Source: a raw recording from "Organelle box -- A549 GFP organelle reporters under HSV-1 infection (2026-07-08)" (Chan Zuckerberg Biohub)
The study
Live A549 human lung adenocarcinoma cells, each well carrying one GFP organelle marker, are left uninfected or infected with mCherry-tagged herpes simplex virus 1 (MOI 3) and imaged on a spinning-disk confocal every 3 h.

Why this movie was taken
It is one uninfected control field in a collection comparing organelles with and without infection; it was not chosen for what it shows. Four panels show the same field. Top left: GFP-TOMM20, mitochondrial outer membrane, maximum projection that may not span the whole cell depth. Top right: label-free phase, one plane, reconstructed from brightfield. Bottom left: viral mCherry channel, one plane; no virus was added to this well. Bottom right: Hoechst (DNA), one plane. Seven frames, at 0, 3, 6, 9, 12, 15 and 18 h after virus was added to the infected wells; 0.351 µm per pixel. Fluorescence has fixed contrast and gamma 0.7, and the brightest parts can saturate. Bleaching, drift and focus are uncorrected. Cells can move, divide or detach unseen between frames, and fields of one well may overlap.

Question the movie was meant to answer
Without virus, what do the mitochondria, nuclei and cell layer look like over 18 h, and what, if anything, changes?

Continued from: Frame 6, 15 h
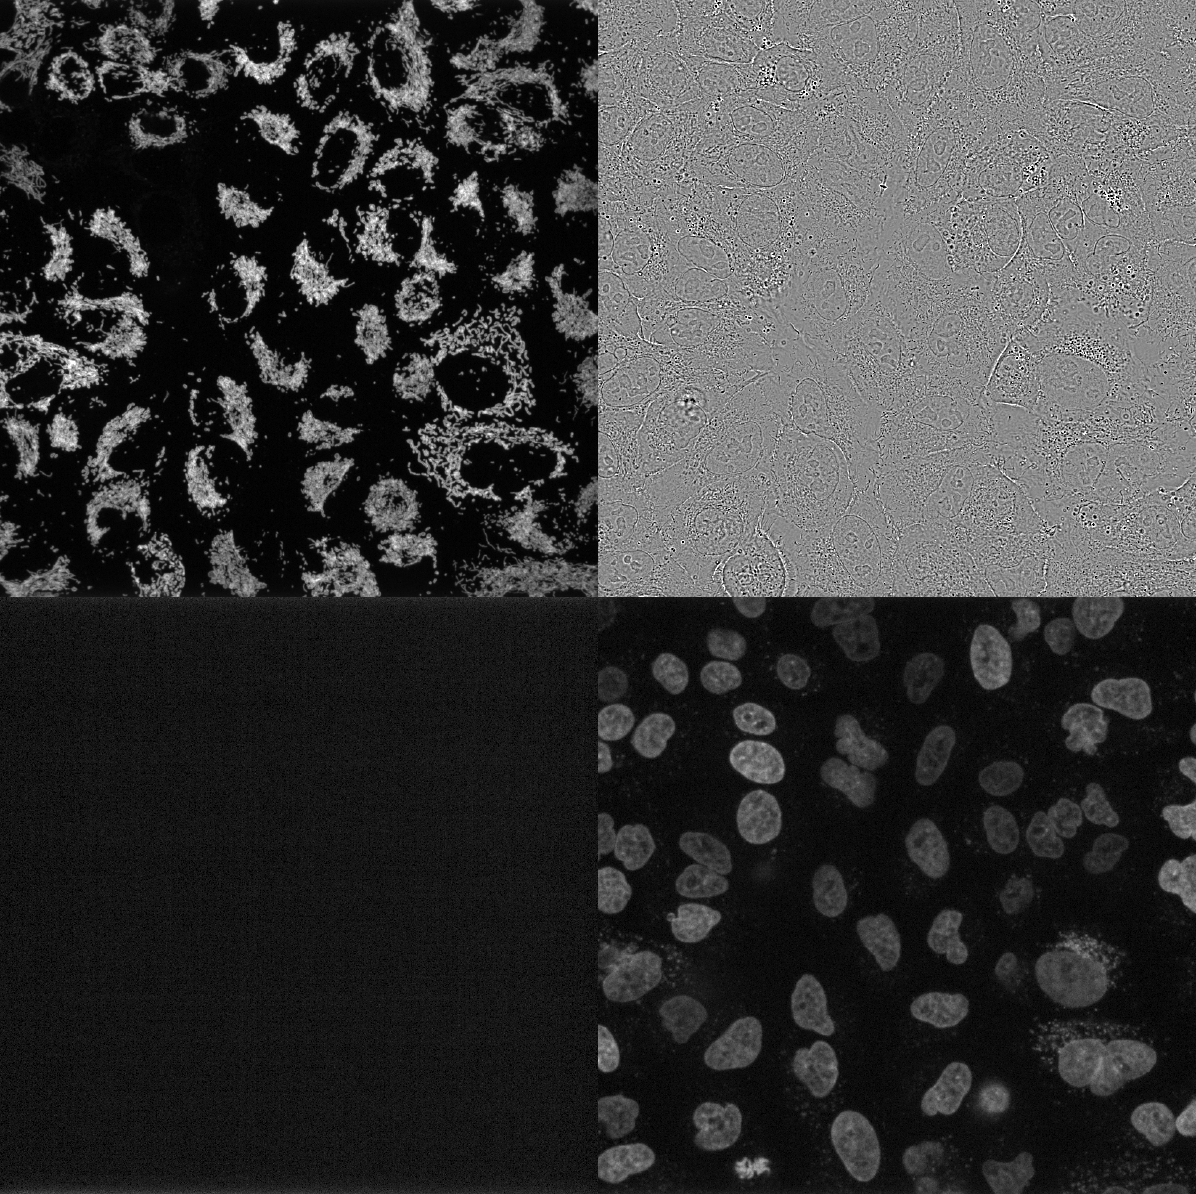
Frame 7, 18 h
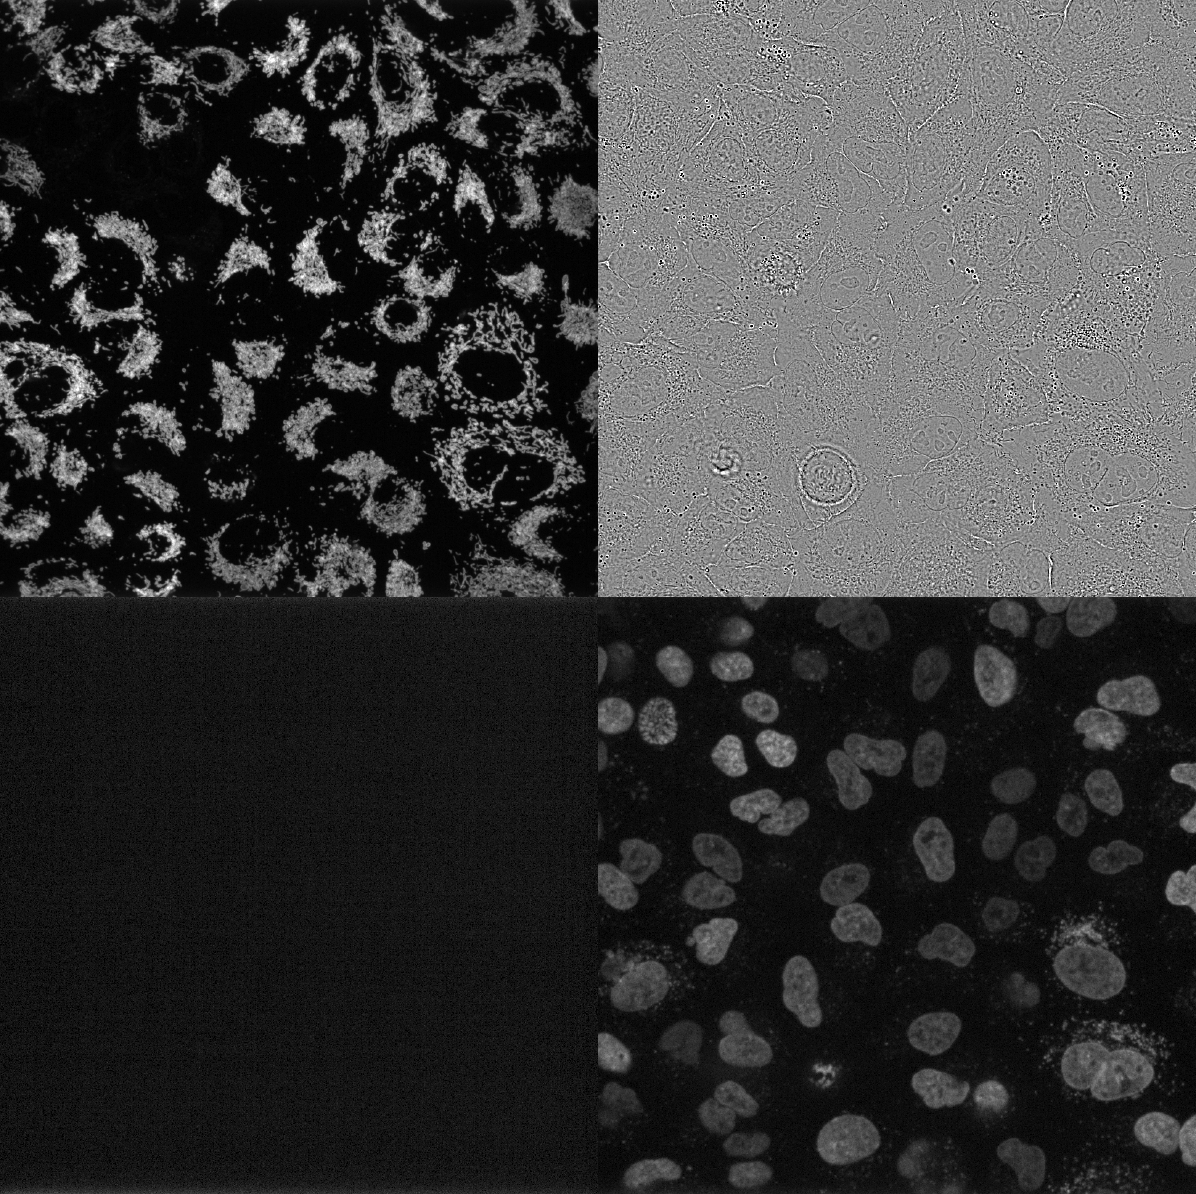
The sheet is still proliferating at 18 h. The lower-edge mitotic cell has left two small nuclei, each with short mitochondria gathering beside it. Just above, two adjoining nuclei and separate TOMM20 clusters replace one nucleus, probably another division. A nearby flat cell has entered mitosis: it is now round with condensed chromosomes, and its few dim mitochondrial pieces may reflect rounding partly beyond the imaged depth.

In the dark TOMM20 region at upper left, two large nuclei have become two pairs. These cells probably express little reporter rather than lacking mitochondria. Beside them, one nucleus has turned granular, suggesting prophase.

The nucleus with the attached bud persists, so its cell has survived probable missegregation so far. A mitochondrial tubule again follows the cleft between the paired nuclei, as expected if both share one cytoplasm. In the thick-tubule cells, the Hoechst specks crowd into a granule-rich zone beside the nucleus and do not preferentially lie on TOMM20-positive tubules, which favours lysosomes or similar granules over mitochondrial DNA nucleoids.

The beaded mitochondria remain confined to some cells, without network collapse. Without virus, then, the layer filled by division and migration, with mitochondria mostly perinuclear outside mitosis and the viral channel still featureless.

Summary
A549 cells kept the sheet growing by crawling into free space and dividing, and they rearranged their mitochondria as they did so. At 0 h the sheet had gaps, some lobed nuclei and one apoptotic-looking cell. Cells spread lamellae into the large gap by 3 to 6 h, and cell-free area fell from about 13% of the field at 0 h to 3% at 6 h and none detected at 15 h. Divisions, some inferred from paired nuclei, recurred throughout, with anaphase or telophase caught at 9 h, at least three mitoses at 12 h and others at 15 and 18 h. Visible nuclei rose from roughly 50–55 to 70–75, although cells crossing the field edge and lobed nuclei also affect that count.

Interphase cells mostly kept mitochondria beside or around the nucleus, probably through microtubule transport. Mitotic cells dispersed them as short pieces, and daughters regathered them within 3 h. In other cells, Drp1-driven fission contributes to that dispersal [PMC8595210]. A few cells kept long, thick tubules for the whole 18 h, while two vesicle-rich cells had beaded mitochondria from 0 h onward.

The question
Largely answered for this field. Without virus, mitochondria stayed mainly perinuclear outside mitosis, nuclei stayed mostly oval or lobed, and an open sheet (0 and 6 h) became continuous (15 and 18 h). Two other uninfected fields also filled in, while one infected field compared with them did not. The 9 and 12 h frames show that mitochondrial dispersal, rounding and DNA condensation also occur during ordinary division, so none of these alone indicates infection. Beading did not spread: isolated mitochondria were no rounder at 18 h than at 0 h, and its cause in those cells stays open. Death was rare, with one likely case at 0 h and one uncertain case (item 4). No signal rose in the viral channel, whereas it rose clearly in that infected field. One field, 3 h gaps and single-plane DNA images cannot give reliable division rates. Hoechst dimmed over time in all three uninfected fields, so a dimmer nucleus is not by itself a biological change. TOMM20 does not report mitochondrial function.

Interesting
1. The thick-tubule cells have large or paired nuclei and did not visibly divide in 18 h. They may be polyploid or senescent: drug-induced polyploid giant A549 cells rarely divide [PMC6199859], and mitochondrial hyperfusion accompanies senescence features in aged human myoblasts [PMC12923047] (persistence clear, cause a guess). Their Hoechst specks do not preferentially lie on TOMM20-positive mitochondria and crowd a granule-rich zone in phase at 18 h, which leans toward lysosomes over nucleoids. EdU, p21 and β-galactosidase would test the state; TFAM and LAMP1 staining the specks.

2. A cell with ringed, clumped chromatin at 12 h was followed by a nucleus with an attached bud at 15 and 18 h. That nucleus had about 60% of the parent's area and 40% of its in-plane Hoechst signal at 15 h, favouring division over slippage. Chromosome missegregation is probable, but the division was unseen. The central cell at 12 h also had a fainter chromosome group apart from its main mass. Imaging H2B every few minutes, then staining centromeres and lamin, would test both.

3. A small rounded body, possibly the remnant of the apoptotic-looking cell, seems to persist from 3 to 18 h. It does not simply move with the sheet: between 3 and 6 h, and again after 12 h, it shifted about 13–25 µm per interval in directions that neighbouring nuclei did not share. It may ride on top of the cells or be carried by one (low confidence, identity inferred between frames, especially after 12 h). Z-stacks with annexin V and a pH-sensitive dye would distinguish these.

4. A vesicle-packed body at left of centre has no nucleus in the DNA plane and kept a compact mitochondrial cluster to 6 h; by 9 h that cluster was gone, while the granular outline lasted to 18 h, when a few scattered mitochondria lay there. It may be a dying cell or a fragment without a nucleus, or its nucleus and mitochondria may lie outside the imaged depth (cluster loss clear, identity open). Z-stacks with a membrane dye and a caspase reporter would separate these.

